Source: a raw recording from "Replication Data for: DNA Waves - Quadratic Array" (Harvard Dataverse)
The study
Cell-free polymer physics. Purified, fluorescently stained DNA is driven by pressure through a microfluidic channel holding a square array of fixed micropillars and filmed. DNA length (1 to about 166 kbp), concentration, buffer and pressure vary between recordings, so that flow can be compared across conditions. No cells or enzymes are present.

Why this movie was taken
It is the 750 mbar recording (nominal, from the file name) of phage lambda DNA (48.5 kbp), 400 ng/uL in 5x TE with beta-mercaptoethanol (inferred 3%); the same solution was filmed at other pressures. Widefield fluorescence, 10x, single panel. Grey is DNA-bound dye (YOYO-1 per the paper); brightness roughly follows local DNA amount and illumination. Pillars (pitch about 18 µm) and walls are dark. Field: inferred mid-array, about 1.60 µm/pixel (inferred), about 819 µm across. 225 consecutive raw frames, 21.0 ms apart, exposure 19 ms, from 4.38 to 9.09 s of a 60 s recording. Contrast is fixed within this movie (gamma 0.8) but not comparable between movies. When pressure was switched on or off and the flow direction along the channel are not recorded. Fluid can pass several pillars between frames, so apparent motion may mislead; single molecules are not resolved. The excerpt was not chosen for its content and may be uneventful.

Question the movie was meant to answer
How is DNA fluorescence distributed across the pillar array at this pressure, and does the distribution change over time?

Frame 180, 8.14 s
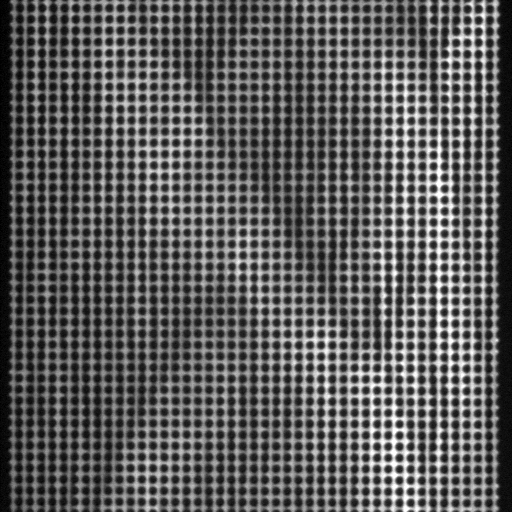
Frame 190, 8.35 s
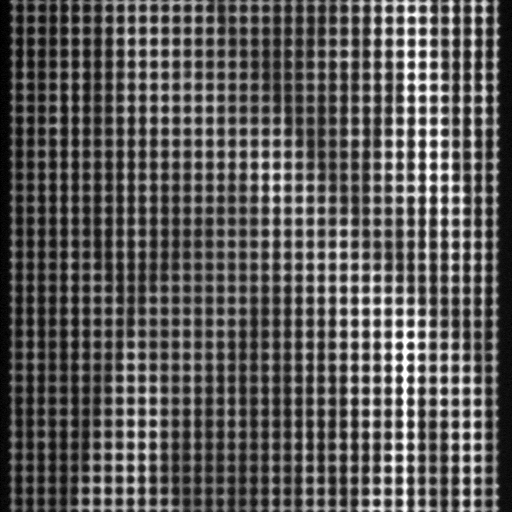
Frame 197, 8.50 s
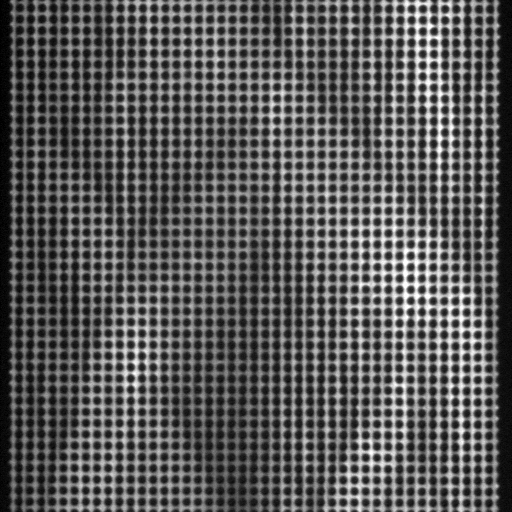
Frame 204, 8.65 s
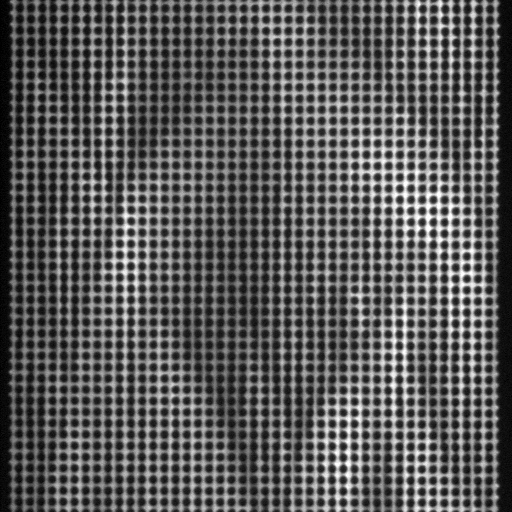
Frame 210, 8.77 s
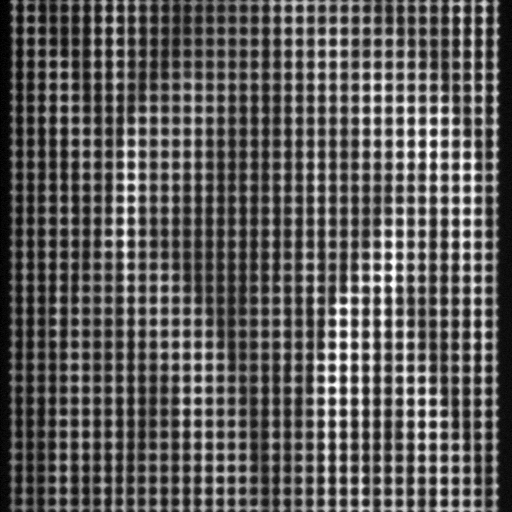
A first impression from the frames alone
Four DNA-rich arms enclose one nearly complete diamond cell of depleted solution. The notes follow the arms one at a time, but at about 8.5-8.8 s they frame a single lens or diamond of DNA-poor fluid. A chevron closes it downstream and two arms of opposite tilt taper it to a point upstream. At 8.65 s it is very roughly 0.5 mm wide and 0.6-0.7 mm long. The notes cite a diamond pattern from other square arrays (PMC10893274). Here one cell seems to assemble, travel and dissolve by about 9.1 s, in a channel only slightly wider than the cell. I infer that the array may favour a cell size close to the channel width, so the side walls may force the pattern to break up and switch sides.

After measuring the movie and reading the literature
A DNA-poor diamond formed by crossing DNA waves
In one movie, four slanted DNA-rich streaks briefly frame a DNA-poor diamond, but in the three movies that show waves such pockets are not detectably more common than in scrambled versions of the same pictures, and no repeating cell size was found.

What could not be tested comes first: there is no channel of another width and no full 60 s recording, so the proposed role of the side walls remains untested. The part that could be tested, a preferred cell or an excess of closed pockets, was not found.

Concentrated lambda DNA pushed through a square pillar array gathers into slanted DNA-rich bands. The reader saw four enclose one DNA-poor diamond. The diamond is real. It enters from the bottom at about frame 193, is fully enclosed at frames 203-215, and has faded by about 218-220. At its deepest it is about 580 um long and 290 um wide, with its minimum at 0.65 of mean brightness. The 0.5 mm quoted is nearer the crest spacing, and the enclosing wall falls to about 0.9 of the mean in places. It travels with the whole pattern at about 0.85 mm/s; that pattern loses half its correlation in about 0.5 s, so its short life is not special.

It is also 1 of 6 such episodes in this movie, with 6 at 1000 and 9 at 2000 mbar. Bands tilt either way about equally, at about 16-18 degrees, and crossing bands naturally leave elongated gaps. Closed pockets occupy 28, 46 and 39% of sampled frames, against 34, 41 and 36% in phase-randomised frames. Because few independent field-lengths pass (5, 6 and 15), the intervals on the difference are wide, about -20 to +20 points. Some settings went the other way: one at 750 mbar gave 51% vs 36%, and 1000 mbar was slightly above its controls for the larger pockets; small pockets at 750 mbar were rarer than in controls. In moving-frame strips of 4-12 mm, no axial repeat exceeds 0.08, against 0.49 for a half-strength synthetic lattice and 0.15 for structureless fields. A negative trough does occur in all three, so weak ordering is possible. Left and right sides are not detectably mirror-paired.

Could processing produce the pocket? It is visible in raw frames, with no projection; the 19 ms exposure blurs by about 16 um. Smoothing affects exact size and depth. The excerpt and field length do limit every count, since pockets touching an edge are not counted.

At 100 mbar only lengthwise streaks are seen; the 50 mbar movie is a sparse array.

The source paper could not be opened. PMC10893274 (opened) already describes a 'repetitive diamond pattern' in the quadratic array, and PMC10603618 two mirror-tilted waves with equal probability, 'as previously reported'. The instability mechanism is theirs, not tested here. What is left as new is a null count.

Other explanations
(1) The array selects a cell size near the channel width and walls force break-up (the reader's inference): about 0.05. The wall test cannot be run. Against: no secondary autocorrelation peak in 3 of 3 movies; left-right mirror correlation -0.15, -0.06 and +0.07, none distinguishable from axially shifted controls (p 0.12, 0.38, 0.07); depleted core far narrower than the ~0.78 mm channel. For: the channel is only a few wave widths across, so walls may matter in ways not measured. (2) A weakly ordered wave train with correlated mates of both tilts: about 0.13. For: the axial autocorrelation has a negative trough in all three strips (-0.15 at 755, -0.23 at 313, -0.22 at 294 um), at 2000 mbar at similar spacing in all four quarters (268-326 um); published work calls the waves regular. Against: the trough moves between halves at 750 mbar (390 vs 716 um) and 1000 mbar (326 vs 684 um); the peak after it is within the structureless range. A 30% lattice would be hard to exclude. (3) Illumination, pillar or display artefact: <0.02. Against: the pocket moves with the pattern, and pockets appear in two other movies. (4) Fixed midline depletion as sole cause: <0.02. For: the midline is slightly dark in this movie's time mean (0.90). Against: it is not at 1000 or 2000 mbar (1.03, 1.07), although these values are relative because the flat field was built from the same movies.

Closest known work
PMC10893274 (opened) is the nearest: same group, quadratic arrays about 800 um wide, 400 ug/mL lambda DNA; repetitive diamond pattern, Fourier peaks within wavelengths of approximately 300 um along and 150 um across the flow, no local bias in 30 s averages. Same: array, DNA, diamonds, crossing tilts. Differs: waves called regular; no closed-cell count found. Our power-weighted mean wavelengths are longer (588-808 um along, 299-342 um across), but that is a different quantity from their peak. PMC10603618 (opened, passages): two mirror-tilted waves with equal probability for circular pillars, which matches our 0.52-0.54 split; its own devices have triangular pillars. PMC9611613 (opened, passages): DNA concentration fluctuations in DLD arrays; no diamonds in the passages read. PMC6368571 (not opened, abstract only): elastic Alfven waves between two obstacles. What is left as new: only the closed-pocket count and its null result.

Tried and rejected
Flat-fielding with the 100 mbar mean was rejected: that movie has strong lengthwise bands and gave a false bright right half. The joint mean of the three wave movies was used, and each movie's own mean as a check. A first tilt histogram had false peaks at +/-90 degrees from edge padding; redone in a check. The 50 mbar movie is a sparse array (36.6 px pitch). The highest off-axis 2D autocorrelation values (0.34, 0.25, 0.19) lie at different offsets in each movie, so were not read as a cell. My first reading of the mirror correlation at 2000 mbar as 3.5 background sd was dropped after a check (p 0.07). Speeds at 2000 mbar for lags of 10 frames or more rest on little overlap.

